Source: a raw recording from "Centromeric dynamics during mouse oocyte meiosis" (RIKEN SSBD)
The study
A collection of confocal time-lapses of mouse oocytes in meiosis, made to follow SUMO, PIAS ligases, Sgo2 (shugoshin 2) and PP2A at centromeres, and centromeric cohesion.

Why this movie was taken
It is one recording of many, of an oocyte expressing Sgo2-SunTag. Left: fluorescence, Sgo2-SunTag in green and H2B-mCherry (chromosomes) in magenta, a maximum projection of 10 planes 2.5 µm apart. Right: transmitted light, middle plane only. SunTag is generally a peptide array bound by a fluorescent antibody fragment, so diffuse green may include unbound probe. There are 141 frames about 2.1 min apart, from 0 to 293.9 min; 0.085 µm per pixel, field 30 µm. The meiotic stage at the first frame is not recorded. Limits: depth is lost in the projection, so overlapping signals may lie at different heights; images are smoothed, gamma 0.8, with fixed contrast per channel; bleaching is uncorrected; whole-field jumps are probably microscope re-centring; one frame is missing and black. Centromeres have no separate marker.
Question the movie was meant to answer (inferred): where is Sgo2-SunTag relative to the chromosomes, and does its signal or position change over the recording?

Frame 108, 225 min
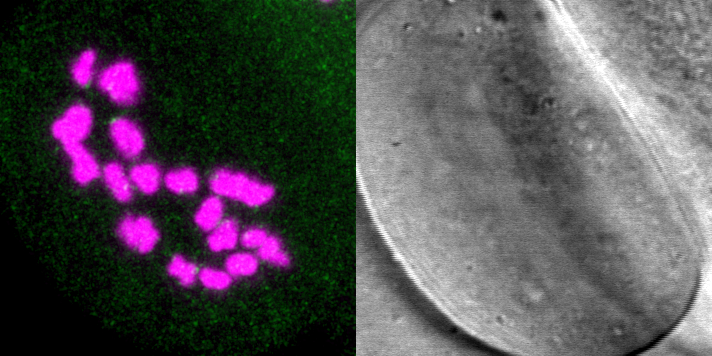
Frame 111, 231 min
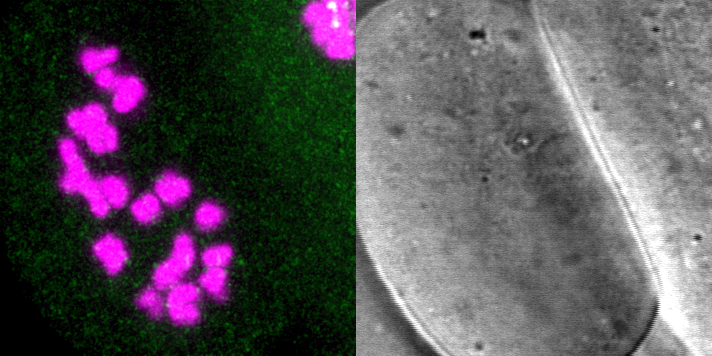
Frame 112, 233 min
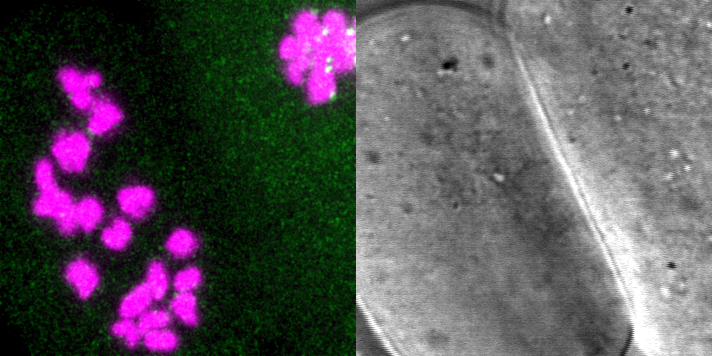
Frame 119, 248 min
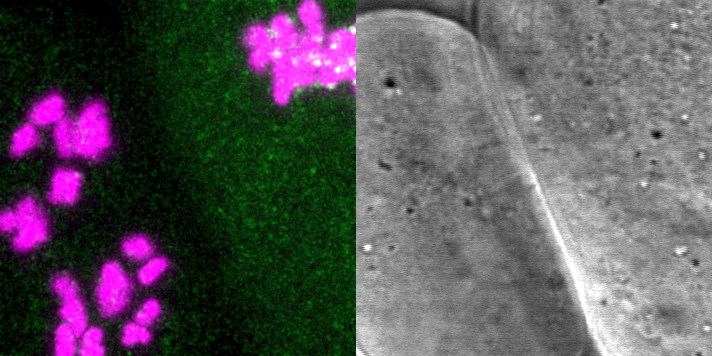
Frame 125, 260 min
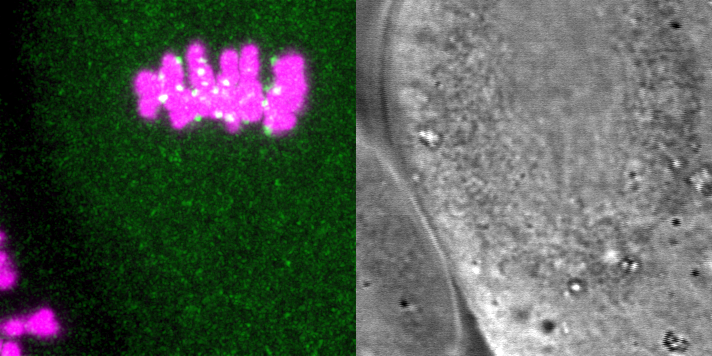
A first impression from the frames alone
Two compartments of one division hold very different Sgo2 loads. Seen: at the same contrast, the oocyte set carries several bright Sgo2 foci while polar-body chromosomes carry only weak specks, less than half as bright. Diffuse signal is about threefold lower across the boundary. The polar-body foci had been brighter at 124-136 min, so these centromeres could load Sgo2 and then lost it or failed to replace it. Inference: the closed polar body may run out of Sgo2 or probe, or lose the Bub1/Mps1 kinase activity that recruits Sgo2. Bleaching of a small compartment that stayed in the imaged field is a serious alternative.

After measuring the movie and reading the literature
Polar body shows dimmer Sgo2 than the oocyte
In two recordings of a dividing mouse egg, chromosomes in the discarded polar body showed much weaker spots of the cohesion protector Sgo2 than those kept in the egg; because the whole polar body was also dimmer, that accounts for most of the gap in one recording but only about half in the other.

At anaphase I half of the chromosomes go to the polar body. Here the microscope followed that half: the sets part at frames 19-23, the egg's set leaves the field, and the polar body is scanned almost every frame until the egg's set drifts back at about 108-124.

The observation is right. In 13 of 13 frames with both sets, at one contrast, egg foci are stronger (92-158 units) than polar-body foci (34-47), which barely exceed detections in empty cytoplasm (24-31). Diffuse signal differs 2.8-4.1-fold. Foci absent from the polar body at frames 26-46 reappear at 56-60, reach 65-69 and fade to 44-52 by 100-107. Loss at meiosis-I exit and return is known in oocytes (PMC12436617). The difference repeats in 1 of 3 other movies (L14); L5 shows no foci, L8 is not testable.

The cause is unresolved, and the decisive tests (sparse imaging, photobleaching, fixed staining) cannot be run here. The reader said that an equal focus-to-diffuse ratio would refute the idea. The raw ratio is similar, but noise inflates it in a dim compartment. I therefore scaled egg spots by the diffuse ratio and injected them into polar-body cytoplasm. The two testable movies disagree. In L7 the polar body is at or near proportional loading: above prediction in 7 of 7 frames at 60-82, and 3 of 10 at 108-118 (mean 43 against 48). In L14 it is below prediction in 13 of 13 frames (41-55 against 59-70 at 78-82), although its chromosomes are blurred and dispersed. Proportional scaling also fails for meiosis-I foci, twice as bright as it predicts. So a dim compartment explains most of the gap in L7 and about half in L14.

Why the polar body is dim is inferred. Continued supply in the egg fits the rise of egg diffuse signal from 18-20 to 40-44 in L7 and its rise under imaging in L14 and L8, and a report that new protein is kept on the egg side of the midbody (PMC10654508). Against it, L5's polar body brightens, and L7's polar body was not clearly dim at birth. Bleaching remains possible, since L7's polar body lost half its diffuse signal over about 100 scans. Projection could contribute: widely spaced planes miss foci, and a thin cell gives fewer bright planes to a maximum. An uncertain black level also shifts the L7 prediction. Reduced Bub1/Mps1 activity (PMC5612927) would fit L14 but has no marker here.

What is left as new is a same-field comparison of tagged, display-scaled Sgo2 in two oocytes. The source paper was not available. It is neither proof of selective Sgo2 loss in polar bodies nor proof against it.

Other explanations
(a) Cumulative bleaching of the PB, scanned on about 100 frames (23-123) while the oocyte set was out of view: about 0.25 as main cause. For: L7 PB diffuse halves (22 to 11); the oocyte is a large reservoir; L14 oocyte foci fall under imaging (111 to 75). Against: L5 PB diffuse rises at the same nominal interval; L7 oocyte foci hold steady over the last 31 min (125 to 124); L14 PB diffuse is already 16-17 at frames 31-43 and 14-15 at 78-84, nearly flat. Not separable from supply here.
(b) True recruitment deficit in the PB (low Bub1/Mps1/CDK1): about 0.2. For: the L14 shortfall (13 of 13 frames) and the extra fall of L7 foci. Against: L7 PB centromeres reload at frames 56-60 to at least the proportional level (7 of 7 frames at 60-82). No kinase marker.
(c) Optics and projection: a maximum projection of planes 2.5 µm apart can miss or dim foci between planes; a thin PB contributes fewer bright planes to the maximum, lowering its diffuse value; depth is unknown. In L14 PB chromosomes are blurred and dispersed, with H2B upper quartile 239 at frame 46 falling to 100 at 77, vs 140-156 for the oocyte set. Likely contributor in L14; untestable in L7 where H2B is saturated. Could explain part of the diffuse gap in every movie.
(d) Noise or display contrast: rejected for the existence of the difference (same frames, same contrast, null detector). Not rejected for exact ratios: if the L7 pedestal of about 6.5 suggested by a check is real, the diffuse ratio is nearer 6, predicted PB foci are lower, and the L7 shortfall disappears; L14 (intercept near 0) keeps its shortfall.
(e) Not a polar body: unlikely; anaphase, furrow and separate membrane at frames 19-36. The PBs look large.

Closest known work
Nearest: PMC10654508 (opened): nascent-translation signal is enriched on the egg side of the meiotic midbody cap and absent on the PB side; the cap retains new proteins in the egg. Same: unequal protein supply between egg and PB. Differs: bulk nascent protein at early telophase, no Sgo2 or centromeres.
PMC12436617 (opened): states that Sgo2 is displaced at meiosis-I exit and recruited again at high levels into metaphase II. Same: loss and return of foci. Differs: no PB comparison in the passages read.
PMC5612927 (opened): Sgo2 centromere localisation needs Bub1 and Mps1 kinase activities; Mps1 is strongly reduced in anaphase I and returns in meiosis II. Basis of the kinase rival; no PB chromosomes in the passages read.
PMC7617652 (opened), PMC8629431, PMC8013787: opened; no PB Sgo2 in the passages read.
Left as new: a same-field comparison of tagged Sgo2 on PB and egg chromosomes, in 2 oocytes, with PB foci that reappear and fade in L7. The cause is not established.

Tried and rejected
Raw focus/diffuse ratio: similar in both compartments in L7, but noise inflates the PB value, so replaced by spot injection.
First injection script gave no output; rewritten with a faster background filter.
H2B red as a bleaching gauge: saturated in L7; confounded by blur and dispersal in L14.
Variance-mean fit for black level: intercept +6.5 in L7, -0.4 in L14; offset unresolved.
Limits of injection: spots were placed in PB cytoplasm rather than on chromosomes, with oocyte templates from later frames.
Last search refused, quota used.

